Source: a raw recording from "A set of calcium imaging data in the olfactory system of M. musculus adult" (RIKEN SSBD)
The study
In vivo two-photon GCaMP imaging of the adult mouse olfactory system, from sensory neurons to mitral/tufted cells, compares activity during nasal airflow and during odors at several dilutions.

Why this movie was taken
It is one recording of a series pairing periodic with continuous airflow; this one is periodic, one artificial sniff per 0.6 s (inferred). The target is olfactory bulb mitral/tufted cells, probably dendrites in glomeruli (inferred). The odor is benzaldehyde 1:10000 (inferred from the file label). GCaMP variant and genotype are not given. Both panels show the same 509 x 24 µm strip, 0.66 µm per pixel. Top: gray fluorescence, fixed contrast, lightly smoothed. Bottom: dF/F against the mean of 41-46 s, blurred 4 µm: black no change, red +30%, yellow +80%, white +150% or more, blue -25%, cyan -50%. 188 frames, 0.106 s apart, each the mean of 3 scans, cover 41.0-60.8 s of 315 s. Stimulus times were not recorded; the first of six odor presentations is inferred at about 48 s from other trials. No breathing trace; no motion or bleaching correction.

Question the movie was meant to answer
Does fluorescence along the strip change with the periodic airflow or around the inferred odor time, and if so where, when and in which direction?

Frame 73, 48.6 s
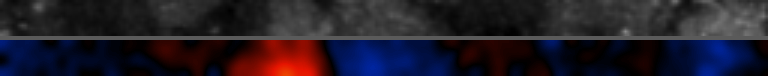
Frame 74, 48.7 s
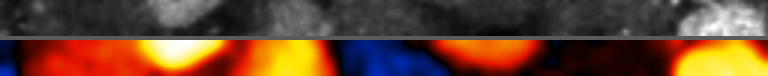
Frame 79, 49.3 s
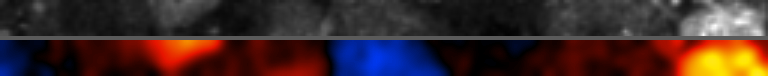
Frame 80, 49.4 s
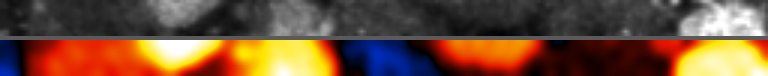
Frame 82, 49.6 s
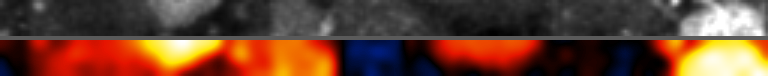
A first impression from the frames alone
Suppression of the middle patch starts as early as the first excitation and does not scale with its neighbours. Seen: at 48.6 s the middle patch is already about 11% below its mean, in the same frame in which only the left-of-middle patch has risen. The dip follows the patch's own oblique border, deepens to nearly 20% as neighbours clear at 49.3 s, and shrinks toward the side facing the left-of-middle patch at 49.5-50.0 s. From the notes: the dip repeats under continuous airflow. Inference: a first-frame dip suits fast inhibition from the adjacent early glomerulus or a direct fall in this patch's own sensory input. Deepening while neighbours dim could reflect slow GCaMP decay after silencing, with scattered light masking the dip when neighbours are brightest.

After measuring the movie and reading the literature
One patch dims as neighbouring patches respond
When a mouse is given an odor, one patch in its olfactory bulb dims for over a second while neighbouring patches light up; the dimming appears in both recordings examined, but its very early start appears in only one.

The early-start claim needs the unaveraged scans and more trials, neither available, and as measured it holds in 1 of 2 movies. The inhibition claim needs a glutamate signal and interneuron silencing; the calcium reading needs a calcium-insensitive channel. None can be run here.

What is seen is narrower. In a strip of mouse olfactory bulb several patches, probably mitral/tufted dendrites in glomeruli, brighten with odor in two bursts 0.6 s apart. One middle patch dims, along its own oblique border, in 2 of 2 movies. At f77-79 it is about 25% below baseline on the gray panel in both, lower than all 144 reference windows in each. The reader's smaller figures, -11 and -18%, are correct for the dF/F panel. The same frames show little movement, and the patch does not dim in 78 later frames when the tissue is displaced.

Timing differs. In the main movie the patch is below every reference window at f73-74, when only the left-of-middle patch has risen, but it was drifting down two frames earlier. In the continuous movie it is at baseline at f73-74 and reaches half its fall about 0.4 s after that neighbour rises. Bleed-through could hide an early dip: at 3 of 4 neighbour upstrokes the patch gains about a tenth of the neighbour's counts. The fourth, the main movie's first, shows none, and each step is near noise. Onset is unresolved.

'Does not scale with its neighbours' is not established: the correlations are -0.13 and +0.59. Indicator decay and local bleed-through could produce the deepening and shrinkage (inference).

Processing matters. Three-scan averaging limits timing to 0.106 s and could make separate onsets look simultaneous; the 4 um blur can mix edges; unsubtracted offset changes depth; the clip holds one of six presentations. These could produce the apparent first-frame coincidence, but not a 25% patch-wide dip.

Against a clean reading, a neighbouring non-responder also falls slightly in the continuous movie (-5.6% at f73-76), and brief movement at f83-85 overlaps the end of the main movie's dip.

Cause is untested. Reduced excitatory input is at least as likely as inhibition from the neighbour: PMC8059884, the nearest paper opened, found suppressed M/T calcium nearly always with suppressed glutamate. How suppression scales with excitation is already debated (PMC11908152). The likely source paper could not be read. This is one patch and two trials of a known phenomenon.

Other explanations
(a) Fast inhibition from the adjacent LoM glomerulus, about 30%. For: at f73 (main) only LoM has risen. Against: M may be falling before LoM; no early dip in the continuous movie; adjacency does not identify a source, since the strip is 24 um high. Untested: needs interneuron silencing.
(b) Reduced glutamatergic drive, about 40%. For: PMC8059884 finds suppressed M/T calcium nearly always with suppressed glutamate. Against: no input channel here, and M shows no airflow-rate modulation (0.011, null 95% 0.028), so airflow-driven input is not evident. Untested: needs a glutamate signal.
(c) The first-frame onset is noise joined to a later dip, about 35%, onset claim only. For: pre-onset drift; continuous movie lacks it. Against: main f73-76 -17.7%, 0 of 142 windows.
(d) Focus or lateral motion, about 4%. Against: a check, above. For: brief matching loss at f83-85 (main) overlaps the end of the dip.
(e) Blood volume, shading or another optical change affecting more than one patch, about 8%. For: the small simultaneous fall of the non-responder in the continuous movie. Against: that fall is far smaller at f77-79, absent in the main movie, and M's dip follows its border. Untested: needs a calcium-insensitive channel.

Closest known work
Nearest opened: PMC8059884, dual glutamate/calcium imaging of M/T glomeruli. Same: whole-glomerulus odor-evoked suppression, in 1.8% (anesthetized) and 21% (awake) of glomerulus-odor pairs, almost never with an excitatory glutamate signal. Left as new: only the timing of one patch's dip against its neighbour, which is unresolved here.
PMC11908152 (opened): suppression grows with excitation across concentrations; it reports that Economo et al. 2016 found excitation a poor predictor of the amount of suppression. Nearest to 'does not scale'. Differs: awake, many concentrations.
PMC6597857 (opened): inhalation-linked suppression in 9% of mitral and 2% of superficial tufted cell-odor pairs. Differs: single cells.
PMC6474342 (Economo et al. 2016): tried, not in the open collection; known through citations only.
PMC7335155 (opened): mixture antagonism in sensory neurons; passages read do not show single-odor suppression.
PMC3610170 (opened): M/T glomerular dynamics; passages read report no such dip.
PMC6367436 (abstract only): lateral inhibition from few, unorganized glomeruli.

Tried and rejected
Airflow-phase folding: M not modulated, while LoM (0.171), far-right (0.184) and R560-620 (0.091) are in the main movie, so the test can find a case. Repeated frames: none. Motion and focus: rejected as cause of the dip; the same test detects the real displacement at f109-112. Scattered-light coefficient from baseline: not usable, M's noise swamps it. Upstroke test for bleed-through: 3 of 4 agree, each near noise. Step fits: onset windows overlap. Correlation with neighbours: opposite signs in two trials, confounded by bleed-through and decay. Not possible here: unaveraged scans, odor-free trial, other five presentations, insensitive or glutamate channel, interneuron silencing.

